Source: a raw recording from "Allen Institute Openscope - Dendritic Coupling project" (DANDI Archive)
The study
Awake head-fixed mice, free to run on a wheel, watch Gabor-patch sequences and natural movies whose familiar patterns are violated in later sessions. Two depths of a visual area are imaged at once to ask whether coupling between apical dendrites and somata depends on how well input matches predictions.

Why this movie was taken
It is one recording of many, not chosen for what it shows, and may be uneventful. Female mouse 662470 (Rbp4-Cre;Camk2a-tTA;Ai93, 85 days), lateromedial visual area; two-photon GCaMP6f in layer 5 pyramidal neurons, brighter when calcium rises. Left: nominal depth 12 µm, aimed at apical dendrites. Right: 360 µm, aimed at cell bodies. Contrast is fixed but set separately per panel; a bright cell can ghost at the same spot in the other panel. Motion-corrected and denoised by the authors; 9.5 Hz, 3 raw frames averaged per frame; 160 frames, 0 to 50.17 s. Scale not recorded. Forward movies: 'worms' 0.8-9.8 and 10.8-19.8 s; 'flower' 20.8-29.8, 30.8-39.8 and 40.8-49.8 s, with 1 s blanks between. Running: 2.5 s means 0-5 cm/s, 0 from about 32.5 s.

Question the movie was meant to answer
How does calcium signal in each plane vary over time, and does it relate to the movies, blanks or running?

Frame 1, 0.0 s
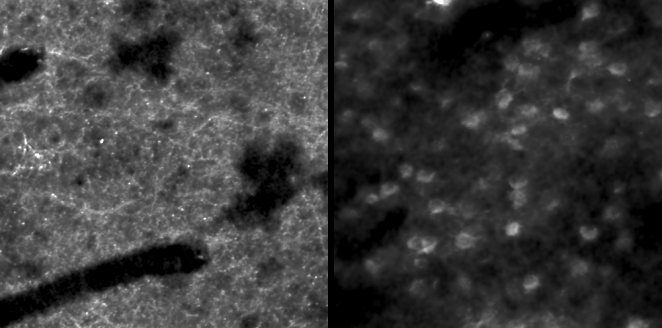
Layer 5 pyramidal neurons are being sampled at two levels: apical tufts just below the pia, and cell bodies deeper down. The tufts gather largely long-range and feedback input, while somata and basal dendrites receive more local and feedforward drive. In other work, somatic spikes travelling back up the apical trunk, or dendritic calcium spikes travelling down, can couple the two compartments. GCaMP6f reports the resulting calcium, rising quickly and decaying over hundreds of milliseconds, so it follows spiking only indirectly. The recording can test whether either compartment changes with the natural movies, blanks or running.

The frame falls just before the first "worms" movie, so it gives a single pre-movie reference. In the superficial plane, tuft branches form a dense mesh interrupted by unlabelled blood vessels; one cluster of branches and puncta stands out, either active or strongly expressing. In the deep plane, many somata appear as rings because the indicator is mostly kept out of the nucleus, and a few, including a compact cell in the close-up, are brighter. One frame cannot separate recent firing from high resting expression or a different focal cut through the cell. Nor does it show which tuft belongs to which soma.

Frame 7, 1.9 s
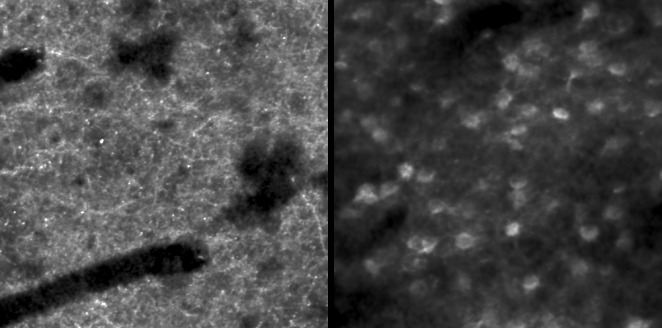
A single tuft branch beside a large vessel has a calcium transient. It is faint before the "worms" movie, bright along its whole visible length by 0.9 s, strongest at 1.3 s and nearly back to baseline now. Such extended signal suggests a dendritic calcium spike or back-propagating action potentials rather than input to one spine, although an axon cannot be excluded. No soma in view rises with it. In primary visual cortex, tuft events confined to one branch are rare and nearly all tuft events also appear in the soma (PMC6974354), so the parent cell is probably outside the deep field. The onset is close to movie onset, but one event cannot show that the movie caused it.

The tuft cluster seen earlier dims by 0.3 s, so its brightness was mostly recent activity rather than high expression. A bright soma cut off by the top edge decays over the same period, more slowly.

Among the somata, two near the deep vessel brighten mainly between 1.6 and 1.9 s, probably from spiking. The background also lifts in both planes, even over the vessels, so this is a field-wide signal rather than local neuropil activity.

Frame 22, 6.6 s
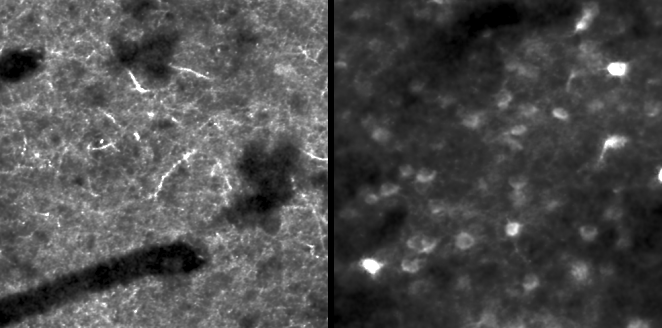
Tuft and soma activity now rise together, strongly but in only a subset of structures. Between 2.5 and 5.7 s the tuft mesh stays near baseline apart from a few short segments at 3.2-3.5 s, while different somata fire in turn: a few brighten at 3.5 s, a cell with a visible process at 4.4 s, and one beside the deep vessel at 5.7 s, which has almost recovered by 6.6 s.

The joint rise starts at 6.0-6.3 s, when a branch by the upper vessel and a short one below the long vessel light with a lower-left soma and a blurred lower-right soma. By 6.6 s many more tuft branches light up along stretches of their length, and several other widely spaced somata brighten, some strongly. Most neighbouring somata do not, arguing against a focal shift. The branches light in two steps, so they probably belong to more than one tuft; back-propagating bursts or dendritic calcium spikes are both plausible. The strong somatic event at 5.7 s came without comparable tuft activity, though that cell's tuft may lie outside the field.

A faint round patch among the tufts matches a bright soma's position, so it is probably a ghost; the thin branches are not soma-shaped. This occurs mid-"worms", so onset or offset cannot explain it.

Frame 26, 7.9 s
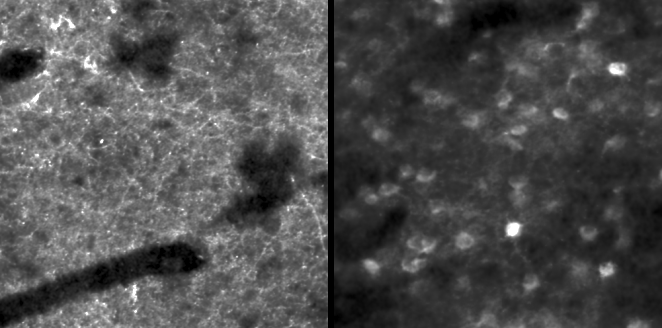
The population burst breaks up into a relay, with different neurons and tuft branches active in turn rather than one event sweeping both layers. Most branches lit at 6.6 s have lost about half their signal by 7.3 s and are nearly dark at 7.6 s. The long branch beside the right-hand vessel that fired alone at 1.3 s fires again at 6.9 s, and others nearby and above follow at 7.3 s. These are nearly gone at 7.9 s, when a separate cluster of short, twisted segments lights near the small upper vessel, probably another tuft or a patch of axon.

Somata also differ in timing. A right-hand cell with a bright process, not the one that fired at 4.4 s, decays from 6.6 s, as expected after a brief burst. The upper bright soma stays near saturation until about 7.6 s, suggesting longer firing; the central soma builds to a peak at 7.6 s and another cell appears at 7.9 s. The round superficial patch waxes and wanes with the upper soma, strengthening the ghost reading.

One pairing begins to recur: the cut-off soma at the top edge and the cluster of puncta at the left of the tuft plane, both bright at 0.0 s, are both bright again at 6.9 s. They may belong to one neuron. With no movie transition here, onset or offset cannot explain the sequence.

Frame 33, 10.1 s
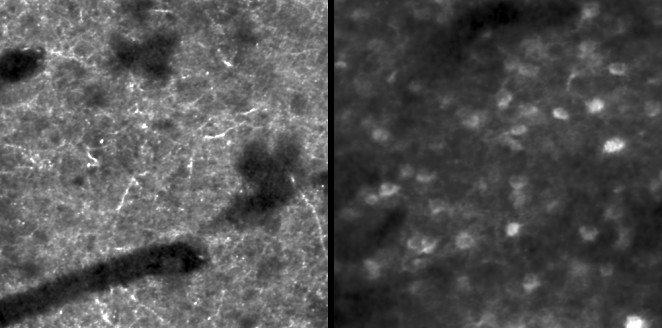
Both layers quieten after the relay, then a new set of tuft branches and somata activates around the end of "worms". The twisted cluster near the small upper vessel is still active at 8.2 s, with added patches nearby, as several upper somata brighten briefly; the cluster is nearly gone by 8.5 s. One soma beside the deep vessel peaks then, and it, the central soma and a lower one decline afterwards, as expected once firing slows and calcium is cleared.

After a lull at 8.8-9.5 s, short branches by the small vessel and near the top edge are at their brightest at 9.8 s. By 10.1 s, in the blank, those are fading while several other thin branches light along their length, and three widely spaced somata, dim at 9.8 s, become bright.

The first branches peak within the frame in which the movie ends, too soon for an offset response travelling through the visual pathway. The 10.1 s wave fits an offset response better, possibly involving feedback to the tufts, but it may simply continue a burst already under way, and the similar burst at 6.6 s occurred mid-movie. Near-synchrony at this frame rate cannot show which compartment led or that they belong to the same cells.

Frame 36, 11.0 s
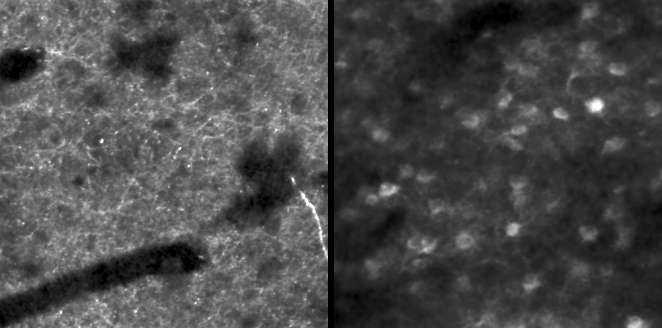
The post-"worms" burst peaks and then collapses, leaving one tuft branch active after the others. Branches scattered across the superficial plane brighten together by 10.4 s, decline by 10.7 s and are near baseline at 11.0 s. Their shared timing suggests branches of one tuft, or several tufts driven together. A short upper branch stays bright until 10.7 s. The branch beside the right-hand vessel remains strongly lit at 11.0 s; it is the one that fired alone at 1.3 s and joined the burst at 6.9 s. Its repeated independence suggests that it belongs to a different neuron from the branches around it, with its own longer burst, more than local calcium within a shared tuft.

Somata are staggered too: one of the upper right-hand cells is already fading at 10.4 s, when its neighbour and a cell beside the deep vessel peak. That neighbour declines slowly, probably after more prolonged firing. The diffuse glow on a superficial branch at its position at 10.4 s is probably ghosting.

The second "worms" presentation starts at 10.8 s without recruiting a visible new burst so far; the surviving branch was active before it. One blank cannot establish an offset response.

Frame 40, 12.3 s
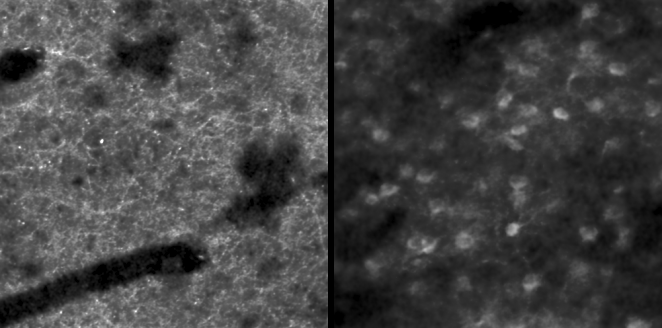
Both layers return toward baseline as the post-"worms" burst ends and calcium is cleared. The surviving tuft branch by the right-hand vessel loses most of its signal by 11.7 s and is almost gone at 12.3 s. The brightest upper right-hand soma fades more gradually, probably because of heavier firing, or because a soma clears calcium more slowly than a thin dendrite. Their overlapping declines do not show that they are the same cell. The compact soma beside it stays bright throughout, which suggests high resting indicator signal more than a new burst.

One soma low on the right briefly rises at 11.4-11.7 s and is fading by 12.0 s, so firing has become sparse. A small spot at the top edge of the tuft plane brightens at 11.7-12.0 s, too limited to identify.

This early part of the second "worms" showing brings no new extended branch event like the one near the first onset, which weakens the case for a reliable onset response.

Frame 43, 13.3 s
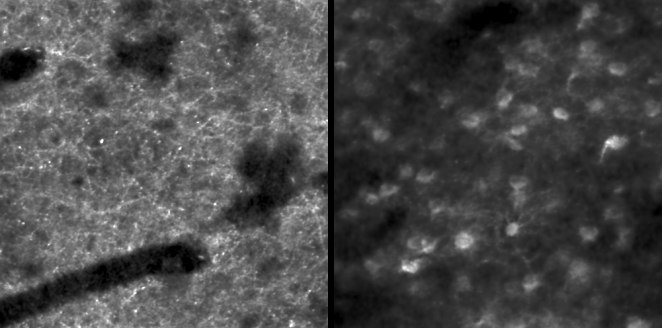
A new, sparse round of somatic activity begins about 2.5 s into the second "worms" showing, after both layers had settled. A right-hand soma starts to brighten by 12.9 s and is strongly active by 13.3 s. Its attached process lights up with it, as expected if a burst of spikes also raises calcium in a proximal dendrite. By 13.3 s a soma below the deep vessel has also switched on abruptly and another nearby has brightened moderately, while most neighbours barely change.

The compact soma lower in the field dims slightly as thin processes around it become clearer. That could be dendritic calcium or a small focal change, so it is not good evidence of spiking.

The tuft mesh stays near baseline until 13.3 s, when it brightens slightly, with small bright patches near its lower edge but no long branch lit. Coupling to the tufts is therefore weak or out of view so far. No movie transition coincides with this activity.

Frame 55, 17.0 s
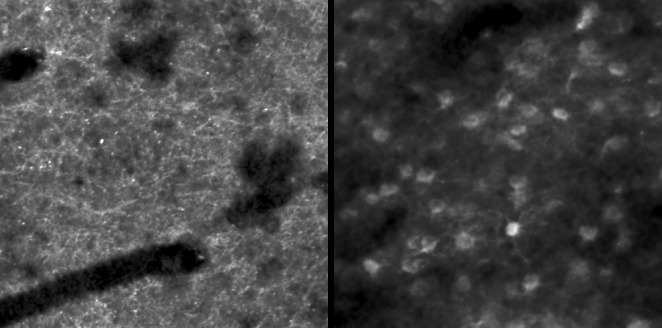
One deep neuron now bursts hard while scattered tuft branches light. First, at 13.6 s, the blurred lower-right soma and the short branch below the long vessel rise together, as they did at 6.3 s. The compact soma is only moderately bright at 13.9 s but saturates from 14.2 s with several processes radiating from it. The thin processes noted at 13.3 s are therefore probably its own dendrites, filling with calcium as spikes spread into them.

Several superficial branches, including a curved one by the right-hand vessel, are bright at 14.2-14.5 s and dark by 15.1 s. The soma stays near saturation to 15.8 s, then declines, consistent with prolonged firing. The rises coincide, but the branches are poor candidates for this cell's tuft: when it last flared, at 7.3-7.9 s, few of them lit, and the right-hand cell with a process also fires again at 14.2-14.5 s. The superficial patch directly over the compact soma tracks it in both bursts, as a ghost would.

Other somata follow at 15.8 and 16.4 s without extended tuft events, so coupling is inconsistent in view. In primary visual cortex about 40% of layer 5 somatic events fail to reach the distal tuft (PMC6974354), so this need not be abnormal. All this occurs mid-"worms", later than any onset effect.

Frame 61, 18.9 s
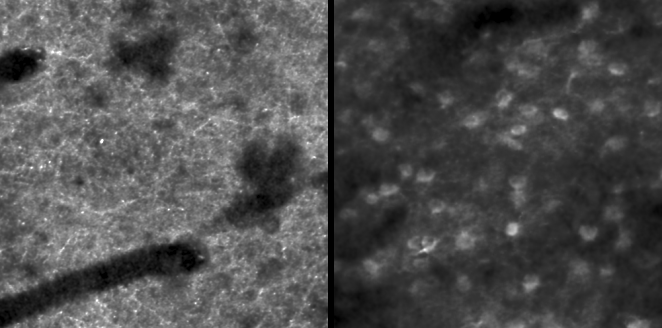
Layer 5 activity falls back to sparse, brief firing as the strongly bursting neuron recovers. Its compact soma dims steadily through 18.9 s and its radiating dendrites sink into the background, as expected when firing slows and calcium is cleared. The somata near the top edge and below the deep vessel also decline. A soma in the upper left of the deep plane, already rising at 17.4 s, peaks at 17.7 s and is mostly back down by 18.3 s, which suggests only a short burst.

The tufts mirror none of this with extended events; a tiny pair of spots at 17.7 s is too local to assign. At 18.9 s several short, separate tuft segments brighten just as one cell of a pair beside the deep vessel becomes active, and a thin process near the upper deep vessel has become clearer since 18.6 s. This may be the start of a new joint episode, but it is weak and unpaired. It precedes the end of "worms" by about 0.9 s, so offset cannot have triggered it.

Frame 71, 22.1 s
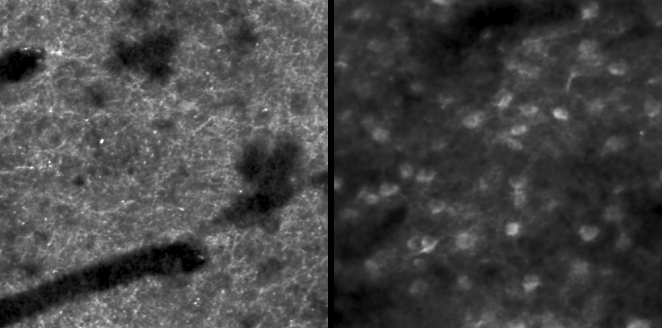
The weak joint signal at 18.9 s grows into a strong, brief burst in both layers, peaking at 19.2 s. One cell of the pair beside the deep vessel then saturates along with a soma at the lower right edge, and two others brighten, while scattered tuft branches light along their length. The branches are already fading at 19.6 s and almost dark by 19.9 s, but the two brightest somata fade over about a second, consistent with heavier firing or slower clearance from a larger volume. Several of the branches below the long vessel also lit at 10.1 s, with the same lower-right-edge soma, so they may be part of its tuft. Bursts reaching the tufts would explain this, although the superficial signal directly over the paired cell may be partly ghost.

The burst precedes the end of "worms" by about 0.6 s, and the blank brings no new wave, so the offset-response idea weakens. Soon after "flower" starts, a thin process near the upper deep vessel and small tuft patches brighten at 21.1-21.5 s, then fade by 22.1 s. No soma visibly joins the process, so it is probably a dendrite of a cell outside this plane. One such event cannot establish an onset response.

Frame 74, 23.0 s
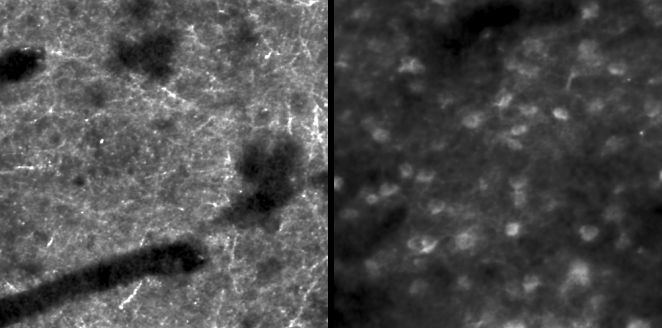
Many tuft branches switch on together by 23.0 s after a quiet second, making this one of the broadest superficial events so far, while only a few somata join. The tuft mesh is flat through 22.7 s, then separate branches light along stretches of their length beside the right-hand vessel, near the upper vessel and below the long one. Such an abrupt, extended rise fits dendritic calcium spikes or back-propagating bursts in one wide tuft or several, more than input at single spines.

In the deep plane, an upper-left soma starts to brighten at 22.7 s and is clearer by 23.0 s, when a blurred soma at lower right, probably partly out of focus, also rises. The short branch below the long vessel rises with that blurred soma for the third time, after 6.3 and 13.6 s, so this pair probably belongs to one neuron or to reliably co-active ones. Most other somata stay level, so many of the remaining branches may belong to cells outside the deep field.

The event falls about 2.2 s into "flower", too late for a simple onset response; a particular scene or internal drive remains possible.

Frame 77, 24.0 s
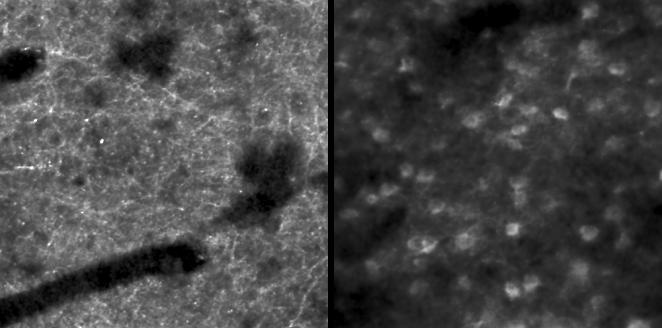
The tuft burst peaks at 23.3 s as the broadest superficial event so far, then collapses within about 0.7 s. Calcium fills connected forks near the upper right edge and many separate branches, favouring regenerative dendritic spikes or back-propagating bursts over single-spine input. The branch below the long vessel is no longer rising at 23.3 s, while one below the right-hand vessel flares then and remains visible at 23.7 s, so several tufts are likely.

Several somata peak with the tufts: the blurred lower-right cell, the upper-left cell and another toward the lower left. All are fading or fainter by 23.7-24.0 s. One lower soma appears at 23.3 s and stays bright to 24.0 s after most branches have dimmed, probably from later or longer firing.

The branches that lit at 14.5 s, including the curved one by the right-hand vessel, light again here while the compact central soma stays quiet. They are therefore probably not that neuron's tuft, and their coincidence with its burst at 14.5 s was co-activity of separate cells. "Flower" continues without a transition.

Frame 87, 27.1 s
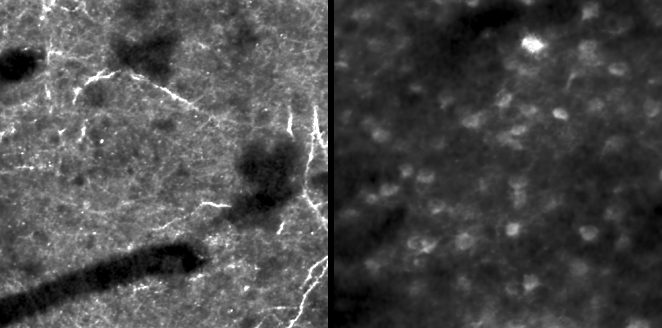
After more than two mostly quiet seconds, the tufts launch another broad burst, covering less of the plane than at 23.3 s but with strong signal in each branch. The lower soma left active by the last burst fades by about 25 s, and both layers stay near baseline until 26.2 s. At 26.5 s calcium rises along branches below the upper vessel, around the right-hand vessel and at the lower right, while no soma clearly changes. At 26.8 s these branches reach full brightness, more light at upper left, and one soma near the top of the deep plane, previously inconspicuous, brightens strongly and saturates by 27.1 s.

The tufts as a whole lead this soma by about one frame, 0.3 s. But many of the branches that light first also lit at 23.0-23.3 s, when this soma was silent, so they may belong to other neurons. The upper-left branches, barely changed at 26.5 s, rise in step with the soma. The order therefore does not show that a tuft spike drove this cell; weak early somatic spikes could also go undetected. Neighbouring somata barely change, so this is selective recruitment. It comes about 6 s into "flower", so movie onset cannot explain it.

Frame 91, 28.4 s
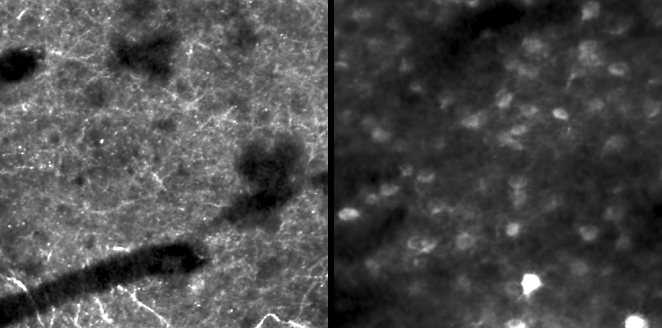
The widespread tuft burst ends, and about half a second later calcium rises in a different set of branches, so activity passes to other dendrites, probably of other neurons. The branches lit at 27.1 s fade sharply by 27.5 s and are mostly near baseline at 27.8 s. The saturated upper soma declines almost as fast, which suggests a short burst.

A looping branch at the lower edge of the tuft plane and one at its lower left are already active by 27.8 s. By 28.1 s segments light at and below the long vessel while two somata at the lower edge of the deep plane brighten. At 28.4 s more branches join there, another lower soma jumps from dim to saturated, and a left-edge cell rises.

The segments at and below the long vessel rise in the same frame as the lower-right-edge soma, and several of them lit with that soma at 10.1 and 19.2 s. They are probably its tuft, although no trunk links them. The loop that leads did not light on those occasions, so it may belong to another neuron, and its lead does not show tuft spikes driving firing. The round superficial patch over the newly saturated soma is probably its ghost. "Flower" is still playing, so no transition explains the switch.

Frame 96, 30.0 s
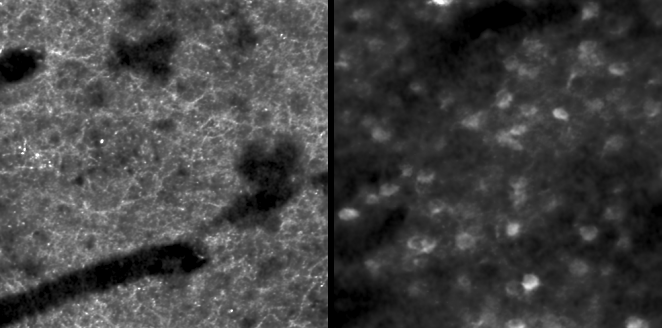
Activity moves to a third set of dendrites as the lower tuft burst ends, then both layers quieten. The branches below the long vessel fade by 28.7 s and are nearly gone at 29.0 s, while the left-edge soma saturates at 28.7-29.0 s and the lower soma declines only afterwards. Their calcium outlasts the dendritic signal, from longer firing or slower clearance.

At 29.0 s, separate branches near the small upper vessel and beside the right-hand vessel light along stretches of their length, peak at 29.3 s and collapse by 29.7 s. An upper-left soma brightens with them at 29.3 s, but modestly. This fits brief bursts or dendritic spikes reaching some cells of this plane, with most of the parent somata probably out of view.

The cut-off top-edge soma, just visible at 29.7 s, is bright at 30.0 s, and the cluster of puncta at the left of the tuft plane brightens with it, as at 0.0 and 6.9 s. The puncta are therefore probably short stretches or spines of that neuron's own tuft crossing the plane, rather than unrelated boutons. The rise straddles the end of "flower" too closely to call an offset response.

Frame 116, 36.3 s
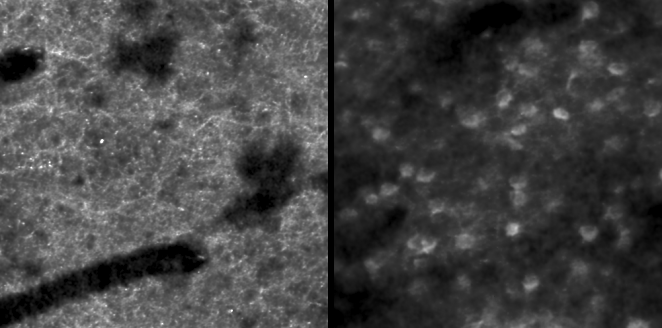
Layer 5 fires selectively early in the second "flower", then both layers quieten. At 30.9 s, just after onset, a soma beside the deep vessel and a central one are very bright while the tufts stay near baseline. The central cell recovers quickly; the vessel-side cell stays near saturation to 31.9 s, suggesting prolonged firing, with its ghost among the tufts. At 31.9-32.2 s an upper right soma saturates as separate tuft branches light along their length.

These are the same branches that lit at 10.1-10.7 s, and the same soma fired then; in the rest of the recording so far neither was active without the other. This is the clearest evidence here that a tuft and a soma belong to one neuron, or to a tightly coupled pair. The branches are nearly dark by 32.8 s, but the soma fades more slowly, consistent with slower clearance or heavier firing.

The broad tuft event about 2.4 s into the first "flower" has no match at 33.1 s, weakening the idea of a scene-locked response. At 34.4-35.0 s a lower right and an upper right soma burst together with only short tuft segments. The lull that follows comes after running ends, so lower arousal may contribute, but similar lulls occurred earlier.

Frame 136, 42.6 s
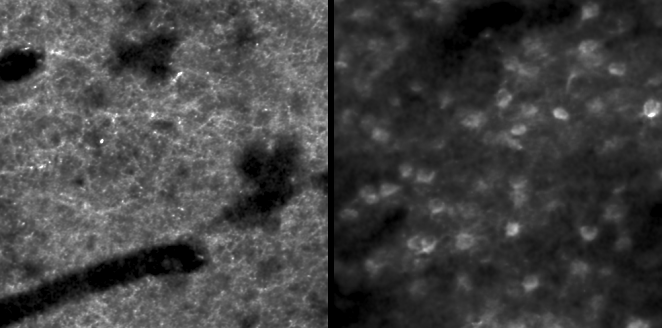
After the lull, layer 5 fires another brief, selective burst in both layers, late in the second "flower". At 38.5 s a branch above the right-hand vessel and a left-edge soma brighten slightly. Tuft branches beside the upper-left vessel peak at 39.1 s as two top-edge somata and the left-edge soma rise; the left-edge cell saturates at 39.4 s, and most have largely recovered by 40.4 s.

Several of these branches also lit at 26.8-27.1 s, and the same upper soma fired then, so they are probably that neuron's tuft. Branches and soma rise in the same frame, as they did at 26.8 s, so neither is seen to lead.

The burst occurs with the wheel still, so running is not required. In the first showing the same left-edge soma rose from 7.6 s; here it rises at about 8.3 s, and the branches that peaked at 8.5 s in the first showing are different ones. Scene-locked drive is therefore possible only for a few somata, and loosely timed.

In the blank, the central soma that fired just after the second onset flares briefly at 40.1 s, and a lower-right soma is active at 39.8-40.7 s. At 42.6 s, 1.8 s into the third "flower", a right-edge soma and short, scattered tuft segments rise, far more weakly than the first showing's broad event.

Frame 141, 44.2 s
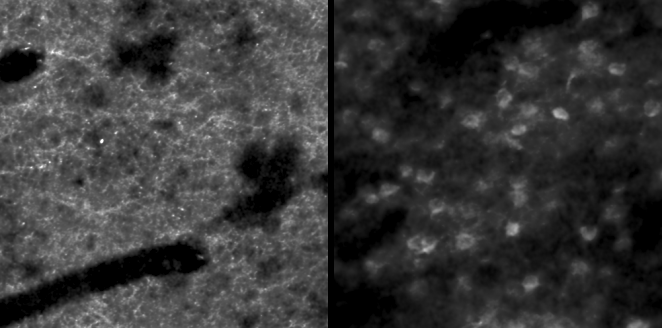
Layer 5 completes a brief, staggered burst in a few neurons, then quietens. The right-edge soma saturates at 42.9 s, when a soma near the upper right of the deep plane also flares. The latter is almost back to baseline at 43.2 s and the former by about 43.9 s, so both bursts were probably short, with heavier firing in the right-edge cell. The cut-off soma at the top edge and, more modestly, one beside the deep vessel brighten only at 43.2 s, so the cells fire in turn. The puncta at the left of the tuft plane light with the top-edge soma once more, supporting a shared neuron.

The short tuft segments below the upper vessel stay lit at 42.9 s and are nearly gone by 43.2 s. They may be local dendritic calcium or a bursting cell's tuft, but no long branches join and ownership is unknown.

The first "flower" drove its broad tuft event 2.2-2.5 s after onset; the same moment now, 43.0-43.3 s, has none, as in the second showing. A reliable scene-locked response is therefore unlikely for that event, although adaptation or the end of running could have suppressed it. The dimming to 44.2 s affects both planes and the vessels alike, so it is mostly background rather than falling calcium.

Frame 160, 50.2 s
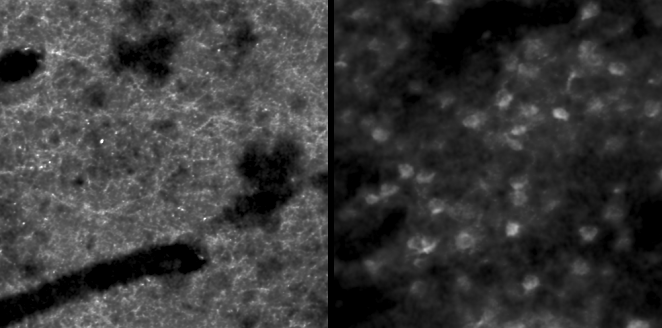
Layer 5 falls to isolated, brief activity in the last six seconds, with no broad tuft event in view. At 46.1 s a left-side soma and one at lower right brighten, while short, twisted segments light at the lower edge of the tuft plane. All are near baseline by 47.3 s, suggesting short bursts, perhaps shared across compartments, but ownership is unknown.

A small joint burst follows at 48.3-48.9 s: a soma beside the deep vessel peaks at 48.6 s as a few branches light near the upper right of the tuft plane, and the top-edge soma and the left-hand puncta fire together again, as at 0.0, 6.9, 30.0 and 43.2 s. That repetition makes a shared neuron likely.

This falls 7.8 s into the third "flower", close to the late bursts of the first two showings, but the left-edge soma that fired in both stays silent and different cells take part, so scene-locked drive weakens. At 50.2 s, 0.4 s after offset, only one small soma is modestly brighter, so the post-"worms" burst is not repeated. Overall, selective and often internally timed bursting fits better than movie-locked responses; running ended too early, and only once, to judge its effect.

